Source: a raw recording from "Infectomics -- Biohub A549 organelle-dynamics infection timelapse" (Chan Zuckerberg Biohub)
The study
An archive of live A549 human lung adenocarcinoma cells carrying fluorescent organelle reporters, imaged in 3D over time on the Mantis label-free and light-sheet microscope, uninfected or infected with Zika or dengue virus. With this marker there are 12 uninfected, 6 Zika and 12 dengue fields.

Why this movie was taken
It is one field of the dengue condition (MOI 5), not selected for its content, so it may be uneventful. Top panel: fluorescence, green = G3BP1 (a cytosolic protein that gathers in stress granules), magenta = mCherry viral infection sensor. From general knowledge, not the record, such flavivirus sensors are anchored in the endoplasmic reticulum and move into the nucleus when the viral protease cuts them. Bottom panel: label-free phase of the same field, one plane. 22 frames, 27.8 min apart, from 5 to 14.73 h after infection (taking the archive's time as the first frame); one frame is empty and black. 0.190 µm per pixel. Fluorescence is a projection that may miss part of the cells' depth, shown with gamma 0.7; bright parts can saturate. Bleaching, drift and focus are uncorrected.

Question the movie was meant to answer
Do the distributions of G3BP1 and the infection sensor, and the cells' appearance in phase, change over these hours of dengue exposure, and if so when and in which cells?

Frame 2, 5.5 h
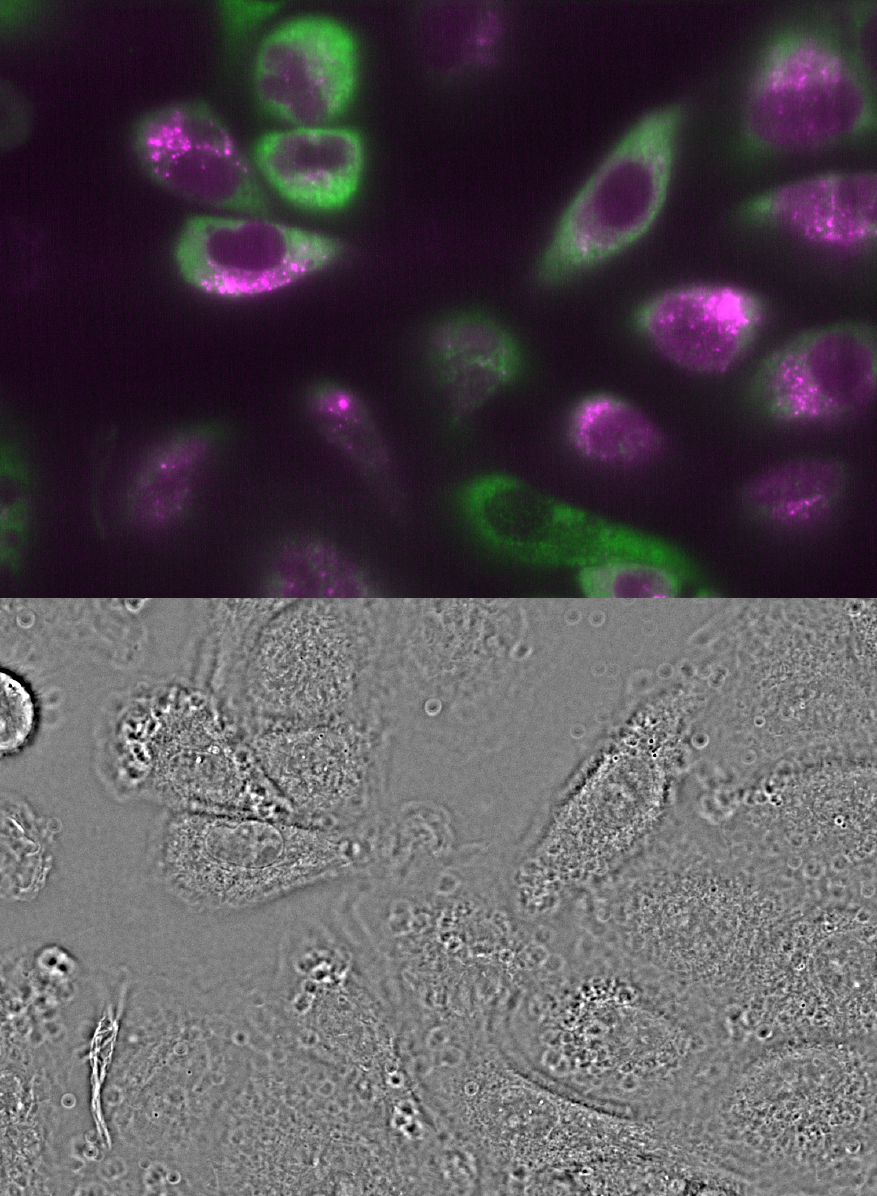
These are A549 lung epithelial cells, exposed to dengue 5.5 h ago. G3BP1 is an RNA-binding protein that normally stays dissolved in the cytosol. When translation initiation stalls, it condenses with untranslated mRNA into stress granules, which dengue is known to suppress in other work. The sensor asks a different question: viral protease, made once the incoming genome is translated on the ER, should release mCherry to the nucleus.

At this point the cells show no clear stress response. G3BP1 fills the cytoplasm smoothly and is excluded from nuclei, most plainly in the spindle-shaped cell and the stacked cluster, with no distinct granules. Its level varies widely between cells, as does the sensor's, probably reflecting reporter expression.

The sensor is mostly in bright perinuclear clumps and puncta, which could be ER-derived aggregates or lysosomal mCherry. Many nuclei also carry a dim, even sensor signal. That might be early cleavage, but baseline leakage or out-of-focus light fits as well, so only a rise over time would point to infection.

In phase, most cells are spread and attached with intact outlines. Several hold clusters of vesicles or droplets beside the nucleus or at their ends, and one rounded cell at the field's edge may be dividing, detaching or dying.

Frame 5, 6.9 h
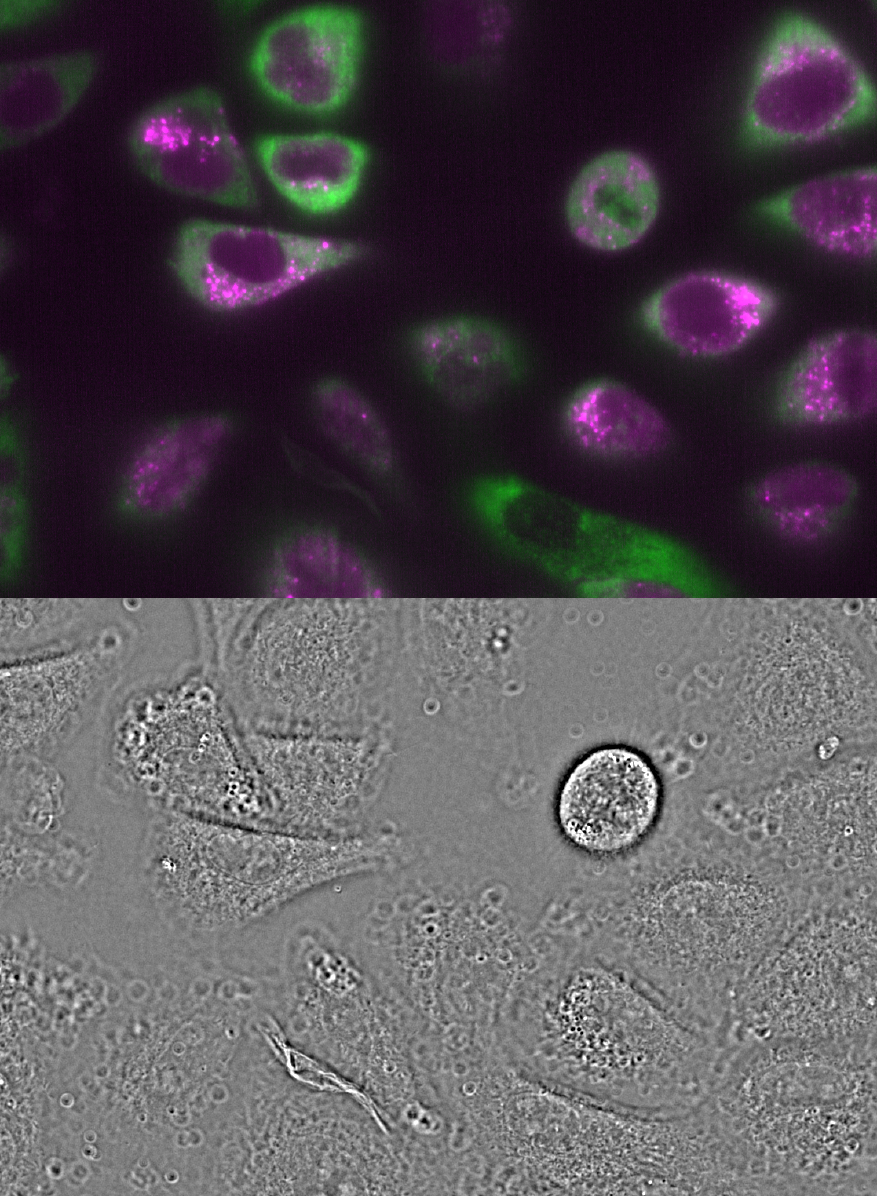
The spindle-shaped cell has probably entered mitosis, the clearest event so far. It is still elongated with an intact nucleus at 6.4 h, after drawing in its ends, and by 6.9 h it is a phase-bright sphere. Its nucleus-shaped sensor signal is gone, and G3BP1 surrounds an irregular central zone that is dark in both reporters. This fits nuclear envelope breakdown, which would let soluble mCherry mix into the cytoplasm while condensed chromosomes exclude both proteins. Death-related rounding is less likely, as the surface is smooth and unblebbed, but only division would settle it.

The rounded cell at the field's edge is replaced by 5.9 h by a flattened cell in the same place, perhaps the same cell respreading after division.

Elsewhere G3BP1 stays diffuse, without stress granules. The sensor's perinuclear clumps loosen or sharpen into puncta in some cells, which vesicle movement or focus could explain. Nuclear sensor shows no sustained rise, so infection remains undetected.

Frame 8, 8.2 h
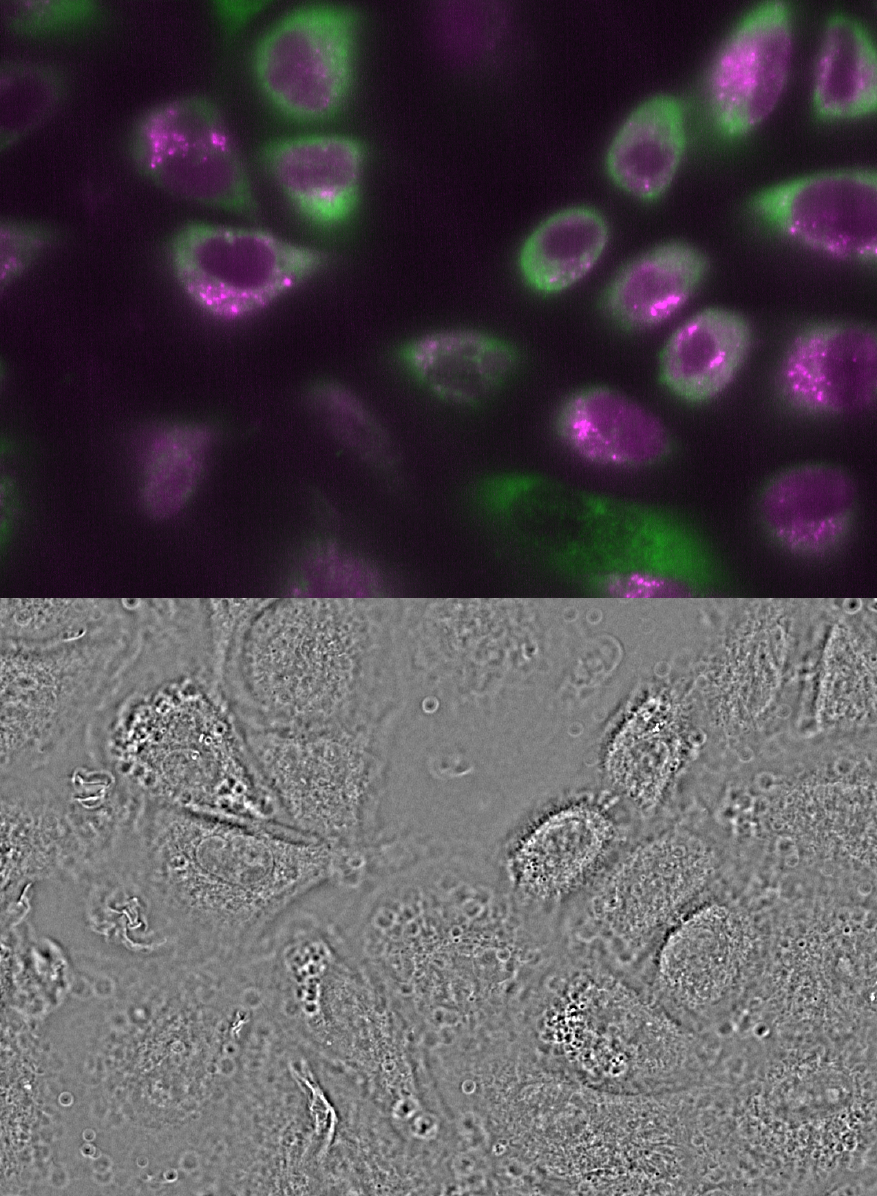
Three cells complete division within about an hour, so dengue exposure has not stopped the cell cycle here. The formerly spindle-shaped cell was indeed in mitosis: by 7.3 h it is two daughters whose compact, crescent-like chromatin excludes both reporters, and they respread from 7.8 h. The cell with large sensor clumps below it rounds by 7.3 h, shows a central chromatin zone at 7.8 h, and is two daughters by 8.2 h. A cell near the field's corner rounds at 7.3 h and has split by 7.8 h.

The clumps survive mitosis intact and pass to both daughters, as expected of vesicles or stable aggregates. The even nuclear sensor disappears with the envelope and returns in daughter nuclei soon after division. That argues for a real, soluble, import-competent mCherry pool rather than out-of-focus light, but its return needs no new viral cleavage.

G3BP1 stays diffuse even through mitosis. Among non-dividing cells most nuclei hold steady, but in the two stacked G3BP1-rich cells nuclear sensor edges up by roughly a third to a half since 6.9 h. The lower nucleus passes from slightly darker than its cytoplasm to slightly brighter. This could be the first protease cleavage, but it is small and uneven between frames, so focus could still explain it.

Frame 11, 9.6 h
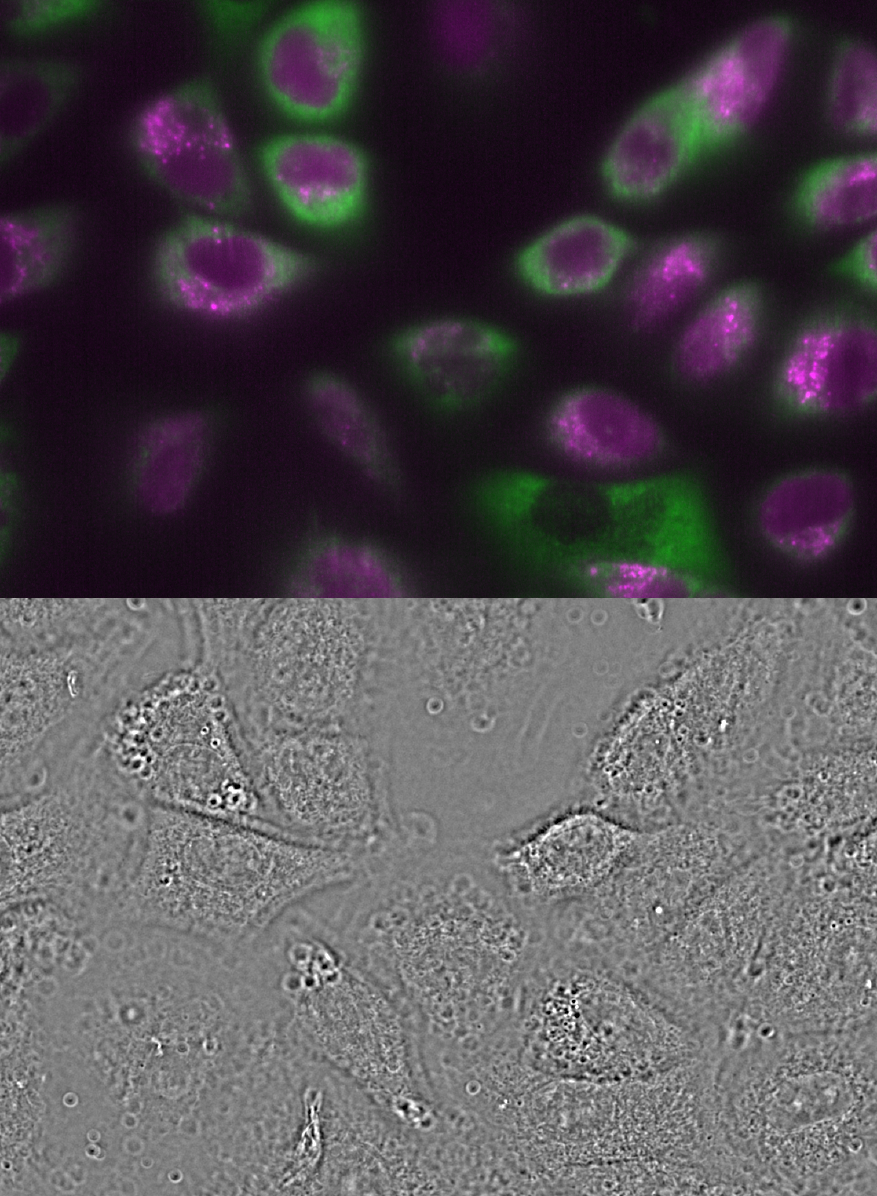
The cells are still cycling and showing no stress granules nearly 5 h into the recording. A fourth division occurs at the field's side edge. The cell is spread with an intact nucleus at 8.2 h and a phase-bright sphere on retraction fibres at 8.7 h, with sensor clumps flanking a central zone. By 9.2 h two flattening cells occupy its place, probably its daughters.

The clump-bearing daughters from the earlier division flatten by 8.7 h. Their compact sensor clumps disperse into puncta, then gather on one side of the nucleus by 9.6 h. Vesicles recruited toward a re-formed microtubule-organising centre would do this, which favours endolysosomes over inert aggregates, though without proof. Their G3BP1 dims, probably because the protein lies in a thinner, wider cytoplasm.

The two stacked G3BP1-rich cells become the first plausible infection candidates. Their nuclei are now about two to three times brighter in sensor than their diffuse cytoplasm, while the vesicle-laden neighbour's nucleus stays nearly level. Their cytoplasmic G3BP1 does not rise with it, so thickness or focus alone is an unlikely cause. In other work a similar ER-anchored reporter begins entering nuclei about 8 h after dengue infection and does not do so in mock-infected cells (PMC9640912). The large G3BP1-rich cell keeps a dark nucleus, but it has almost no sensor and so cannot report infection.

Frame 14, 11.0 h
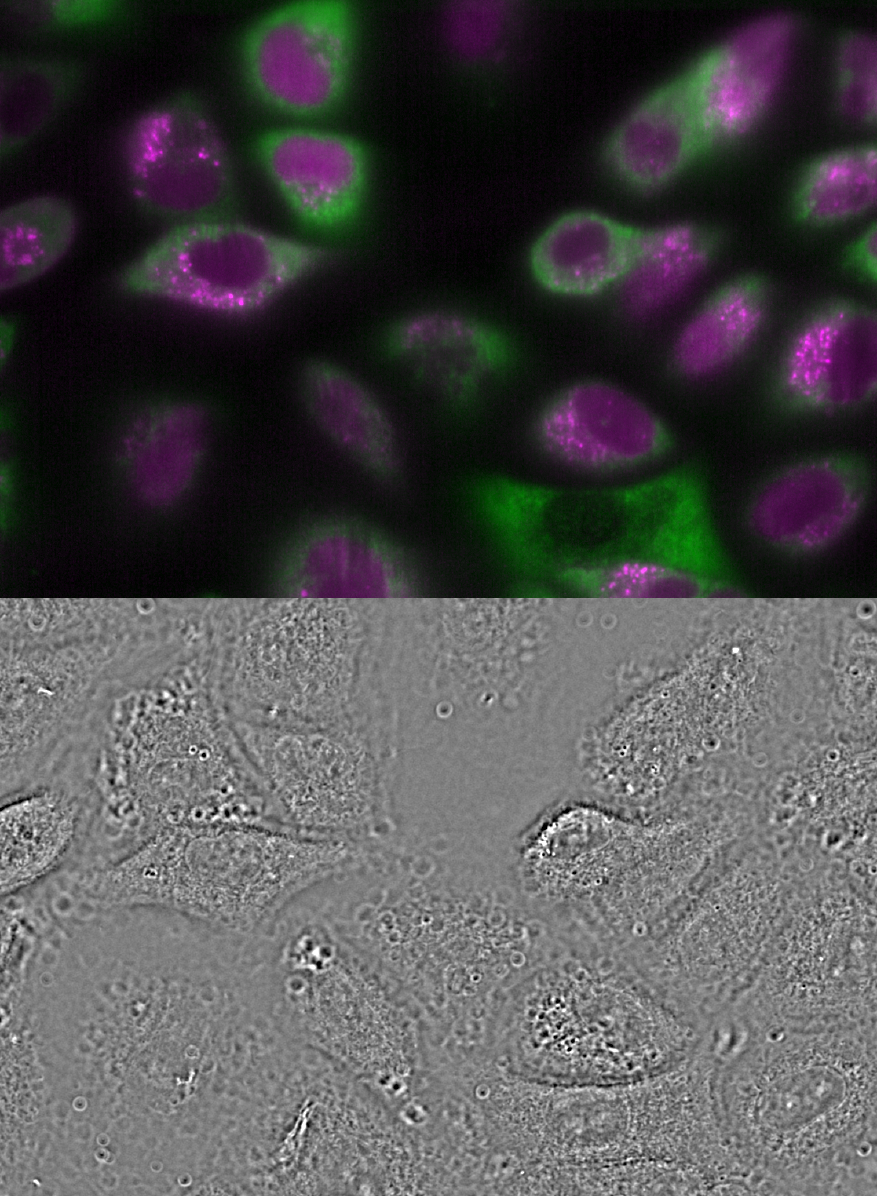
Nuclear sensor keeps climbing in the two stacked G3BP1-rich cells, strengthening them as infection candidates. Both nuclei brighten by about half between 9.6 and 11.0 h and are now roughly five to seven times brighter than their diffuse cytoplasm. The rise runs through successive frames and remains once the field-wide drop in background at 11.0 h is allowed for. Nuclear G3BP1 stays low, so more cell lying above or below the nucleus does not explain it. Steady release of soluble mCherry by viral protease would produce this, although only a comparison with uninfected cells ties it to virus. Nuclei in the vesicle-laden cell and the cell beneath it barely change.

The cells still form no stress granules: G3BP1 stays smooth and cytosolic, including in the large G3BP1-rich cell.

The edge cell beside the vesicle-laden cell contracts sharply. It is spread at 10.1 h, a phase-bright rounded body almost out of the field at 10.6 h, and by 11.0 h a compact oval with its puncta gathered centrally. This could be retraction, or a division whose other daughter lies beyond the field. A small G3BP1-rich cell also draws in its tapered end and rounds up against its neighbour, its nucleus intact.

Sensor puncta blur and resharpen across several cells together, which suggests focus.

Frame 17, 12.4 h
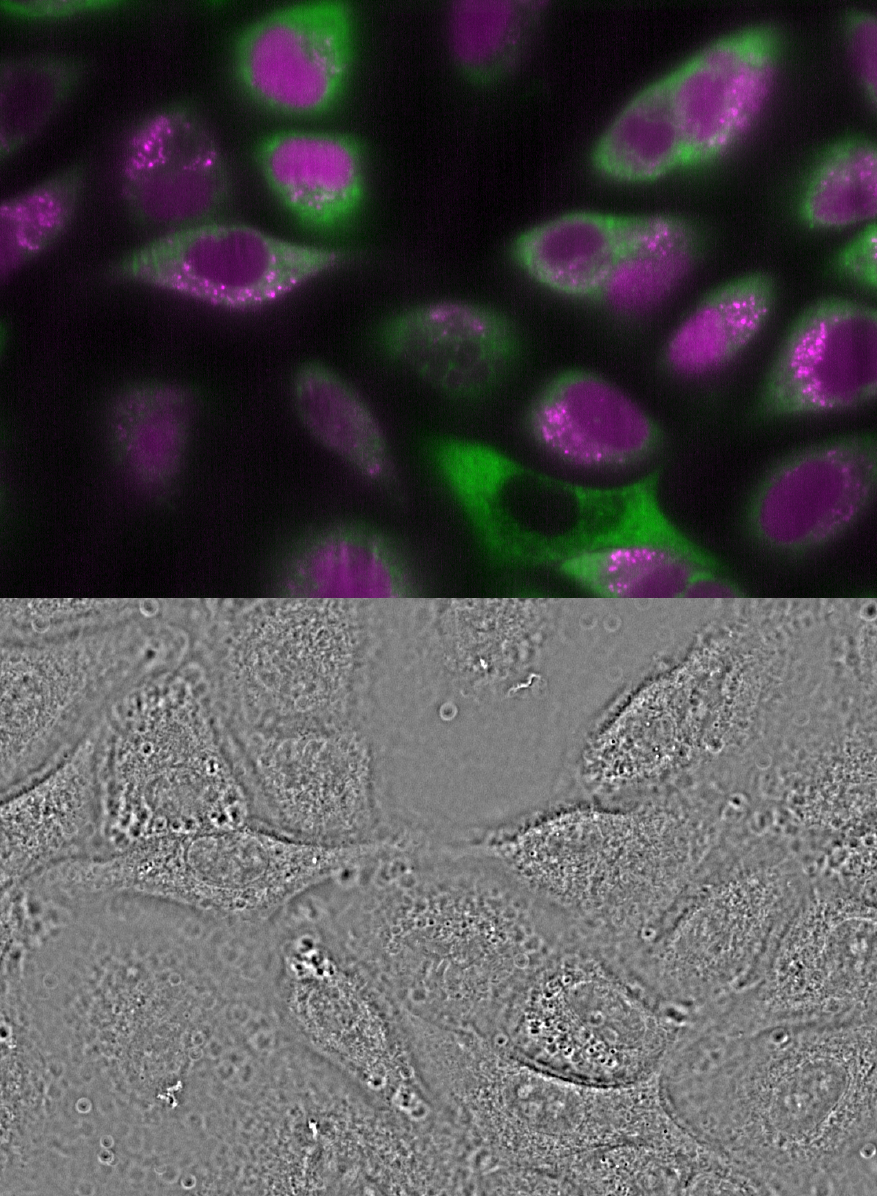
The nuclear sensor rise persists and spreads to more cells, as expected if viral protease is accumulating. The two stacked G3BP1-rich nuclei brighten by a further third or so from 11.0 to 12.4 h. One elongated cell in the right-hand group joins them: its nucleus brightens by about half from 11.5 to 12.4 h and separates from its puncta, and its sister's nucleus, from the division at 8.2 h, begins to brighten too. Several other nuclei change little. In uninfected fields of the same experiment, nuclear sensor stays nearly level over these hours, so reporter build-up alone is an unlikely cause. Sharper focus may exaggerate the newest rises.

The cells remain free of stress granules at 12.4 h. The contracted edge cell beside the vesicle-laden cell has respread by 11.5 h. No second daughter is visible, but the field cuts the cell, so retraction and division remain possible. The large G3BP1-rich cell remodels by 12.4 h, extending one tapered end while its margin curves inward; its G3BP1 stays diffuse around a sharper, dark nucleus.

In the dim central cell, G3BP1 outlines several round compartments that exclude both reporters, clearest from 11.9 h. These are probably vacuoles, though a lobed nucleus is possible, and nothing links them specifically to dengue.

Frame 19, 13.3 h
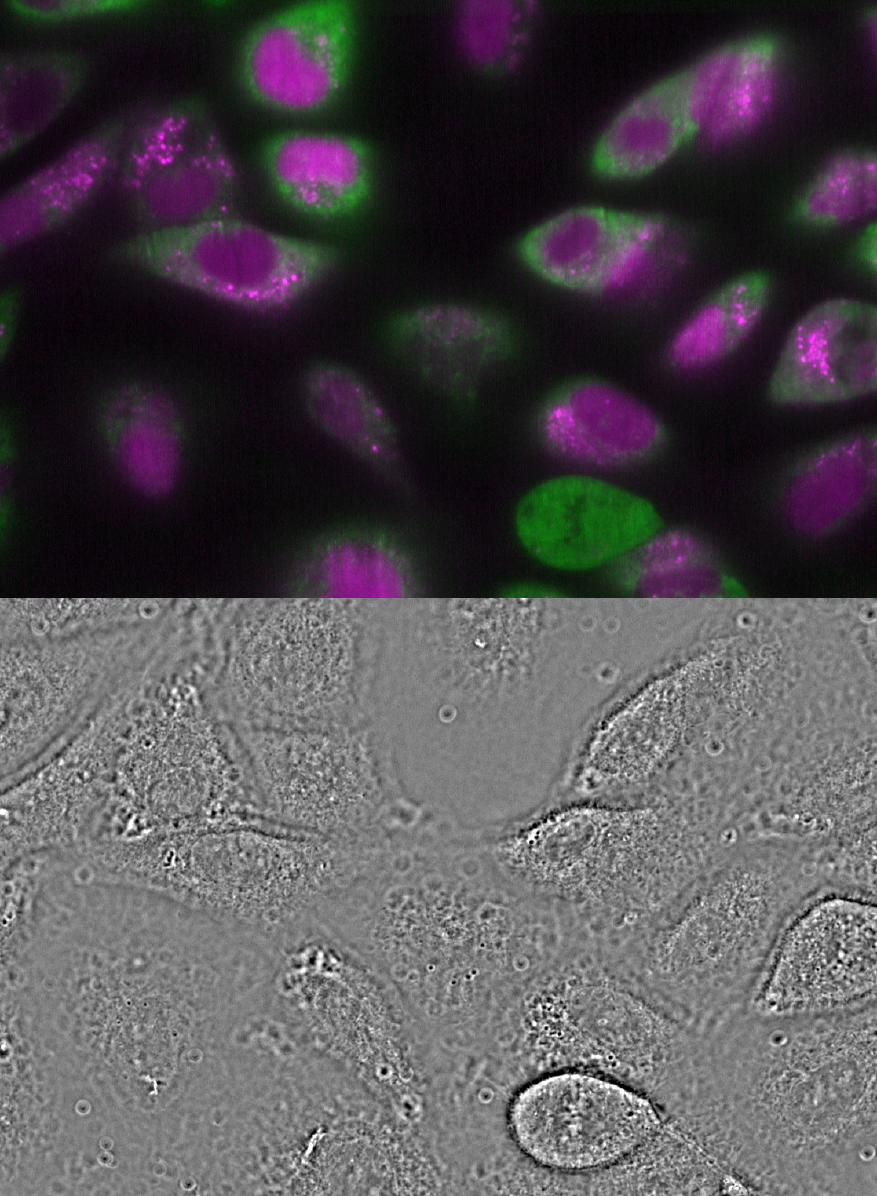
Two more cells enter division, so the population is still cycling more than 13 h after dengue exposure. The large G3BP1-rich cell shows the sequence best. Its nucleus excludes G3BP1 at 12.4 h, but by 12.9 h G3BP1 has nearly filled it while the cell is still tapered, as expected when the nuclear envelope opens. By 13.3 h the cell has rounded, trailing a retraction fibre, and a narrow, irregular band across its middle excludes G3BP1, probably chromosomes aligning at metaphase. A cell at the side edge next to the elongated cell follows: it contracts into a phase-bright body and its sensor-filled nucleus gives way to a patchy zone, probably early mitosis; division would confirm it.

Nuclear sensor now rises across much of the field, as expected if protease is active in more cells. The stacked pair gain almost another third since 12.4 h. Two nuclei that had lagged, in the cell beneath the vesicle-laden cell and in a dim, spread cell, brighten by about 1.6 times, while the elongated cell levels off. Uninfected fields show no comparable rise, although small gains in the remaining cells could be focus.

G3BP1 forms no clear stress granules. In the central cell, the round compartments blur by 13.3 h, so their loss is uncertain.

